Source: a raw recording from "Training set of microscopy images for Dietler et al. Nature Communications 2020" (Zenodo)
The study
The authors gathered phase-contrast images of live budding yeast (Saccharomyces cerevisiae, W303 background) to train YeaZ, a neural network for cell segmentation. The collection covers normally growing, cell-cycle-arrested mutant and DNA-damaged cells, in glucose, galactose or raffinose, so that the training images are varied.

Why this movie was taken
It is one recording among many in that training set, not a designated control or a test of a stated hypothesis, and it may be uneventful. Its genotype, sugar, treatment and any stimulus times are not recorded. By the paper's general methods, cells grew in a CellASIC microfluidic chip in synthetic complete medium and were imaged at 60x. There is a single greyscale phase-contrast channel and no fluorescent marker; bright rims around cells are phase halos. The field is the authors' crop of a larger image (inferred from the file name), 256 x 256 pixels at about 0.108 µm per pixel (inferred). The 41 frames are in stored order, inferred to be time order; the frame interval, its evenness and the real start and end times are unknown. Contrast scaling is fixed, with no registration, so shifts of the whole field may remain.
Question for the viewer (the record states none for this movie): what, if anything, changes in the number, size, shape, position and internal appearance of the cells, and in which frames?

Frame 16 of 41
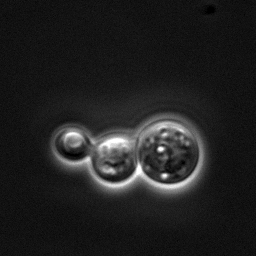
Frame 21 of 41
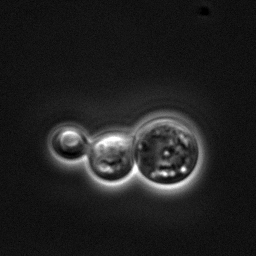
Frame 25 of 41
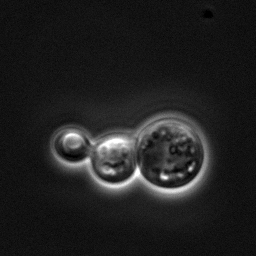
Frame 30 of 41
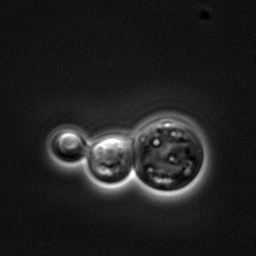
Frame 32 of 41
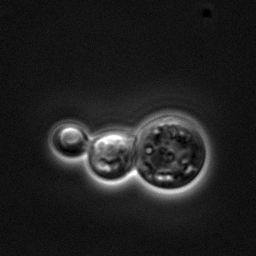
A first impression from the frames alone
Abrupt change from near-stasis to fast, even, bud-free expansion. Seen: the cell gains only about 0.4 µm in width over roughly 18 frames, then about 1.2 µm in the next 11, all round and without a bud, while two touching neighbours keep their sizes. Known: budding yeast in G1 or held before budding can expand over the whole wall. Inference: this may be exit from a lag, a medium or inducer change, or faster vacuole filling. At the inferred scale the cell is about 260 fL if spherical when it stops, very large for an unstressed haploid, so a released G1 arrest, diploidy or old age are all possible. An uneven frame interval could exaggerate the change, but it could not explain why the neighbours do not grow.

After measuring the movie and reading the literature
One yeast cell speeds up growth, then buds
In the one growing yeast cell of this movie, slow rounded enlargement became about three to four times faster per frame near frame 18 and nearly stopped near frame 29, four to five frames before a bud was plainly visible; the cause of the speed-up is unknown.

The claim rests on one of one growing cell in one movie. The tests that would give its cause, timestamps, a medium log, strain and other live cells, cannot be run.

A large yeast cell touches two smaller ones whose interiors hardly change through frame 32. These are probably dead or dormant; stillness is the only evidence. The large cell enlarges from the start. With frames registered on the neighbours, its right edge advances 0.34 um in frames 1-18 and 0.83 um in frames 18-29, while the contact stays in place. Its height grows 0.38-0.52 and then 0.80-0.85 um. Edge tracking, threshold widths and area agree on a 2.7- to 3.8-fold increase per frame near frames 17-18.

This corrects two things. The first reader's 1.2 um is close to the gain of the whole period rather than the fast phase, and 'near-stasis' is too strong. My own circle fit had given about sixfold, but it used only the lower-right arc and exaggerated the size change; I withdraw that figure. Growth on every side is not shown: the top edge accelerates little, and the upper outline could not be fitted.

A two-slope curve beats smooth curves in most tests, but one edge series without the odd frames 17-18 slightly prefers a smooth cubic. A discrete switch is therefore likely, not certain. Height nearly stops at frame 29. The contact deforms at 32-33, and a bud is plain at 34. Slowing of the mother around budding is ordinary biology, modelled in PMC6763471.

The best account is growth resumption or acceleration in an unbudded cell, about even odds. Rising internal motion seemed to support waking, but the change across the kink is not significant and is confounded by falling contrast, so I dropped it. Uneven frame intervals remain possible: they need only a three- to fourfold change, and non-growing neighbours do not test that. A one-percent brightness step in static cells lies at frames 16|17, and debris arrives at frame 12, so a pause, refocus or medium exchange near the kink cannot be excluded.

The raw images were not projected, and registration only moves whole frames, so processing did not create the edge movement. The crop, however, hides any synchronous change in other cells.

The nearest paper opened, PMC3891604, already shows variable single-cell lags, with some cells never resuming; PMC6303054 shows linear isotropic growth before budding. The source paper, in the passages read, gives no growth curve or log for this file. What remains is one size trace of known behaviour, of low interest without time stamps.

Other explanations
1. Longer frame intervals after about 18: about 0.2, raised because only a 3-4-fold change is needed. The neighbours' lack of growth does not test it, since non-growing cells do not grow at any interval. Neighbour decorrelation does not rise threefold at 18, but it is a weak clock, probably focus drift. The interval would have to shorten again at 29, or true slowing coincide; bud growth with little mother growth favours true slowing at 29.
2. Experimenter's change of medium, inducer or arrest: about 0.15 as the specific trigger. The dataset contains pre-Start-arrested cells; debris appears at frame 12 and a small optical step at 16|17. No log links any of these to the cell.
3. Water or vacuole swelling: about 0.1. The interior changes visibly from frame 21. Phase contrast does not give mass.
4. Focus, tilt or vertical displacement of the cell: about 0.05. Shape-from-arc bias is real and inflated my first ratio; focus or tilt may add to the dip at 17-18 and the weak upper-edge change. It cannot easily give the right-edge displacement with a stationary contact and equally sharp neighbours.
5. Smooth acceleration, no discrete switch: not excluded; one edge series without frames 17-18 prefers a cubic. 'Abrupt' is likely, not certain.

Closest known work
Nearest: PMC3891604 (opened, passages). Same: after a sugar shift single cells lag for different times and some never resume. Differs: lag scored by first budding or division, with a known shift; here there is no known shift and one cell. Left as new: only a size-per-frame trace of one cell.
PMC6303054 (opened, passages): isotropic pre-bud growth with linear diameter, bud soon after release, mother size maintained. Differs: no slow-to-fast change in what I read.
PMC6763471 (opened, passages): mother then bud volume trajectories; matches the later slowing.
PMC9217925 (opened, passages): piecewise-linear mass growth of single budding cells; 0.55-0.85 pg/min, smaller rate changes, S/G2/M.
PMC10130656 (opened, passages): growth attenuation in prolonged arrest; could explain slow growth, not acceleration.
PMC4811765 (opened, passages): starvation restricts intracellular mobility; no longer used as support.
PMC2440520 (opening only): bud emergence on exit from quiescence.

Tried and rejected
First edge finder locked onto granules: discarded. Circle fit to the lower-right arc: break times kept, sizes and fold-change withdrawn after direct edge tracking disagreed. Upper-sector circle fits failed. Registration on neighbours fails from frame 33, and from about 29-32 the whole cell shifts as the contact deforms, so the right edge alone is not used there. Interior-motion trend: confounded by contrast and not significant across the kink, dropped. Neighbour decorrelation as a clock: inconclusive. Bud area before frame 35 contaminated: not used. Processing check: nothing was projected, and registration only shifts frames; averaging was limited to narrow line bands. The crop hides other cells. The contrast scaling is fixed. Ten searches found no exact match, which is a limited search.

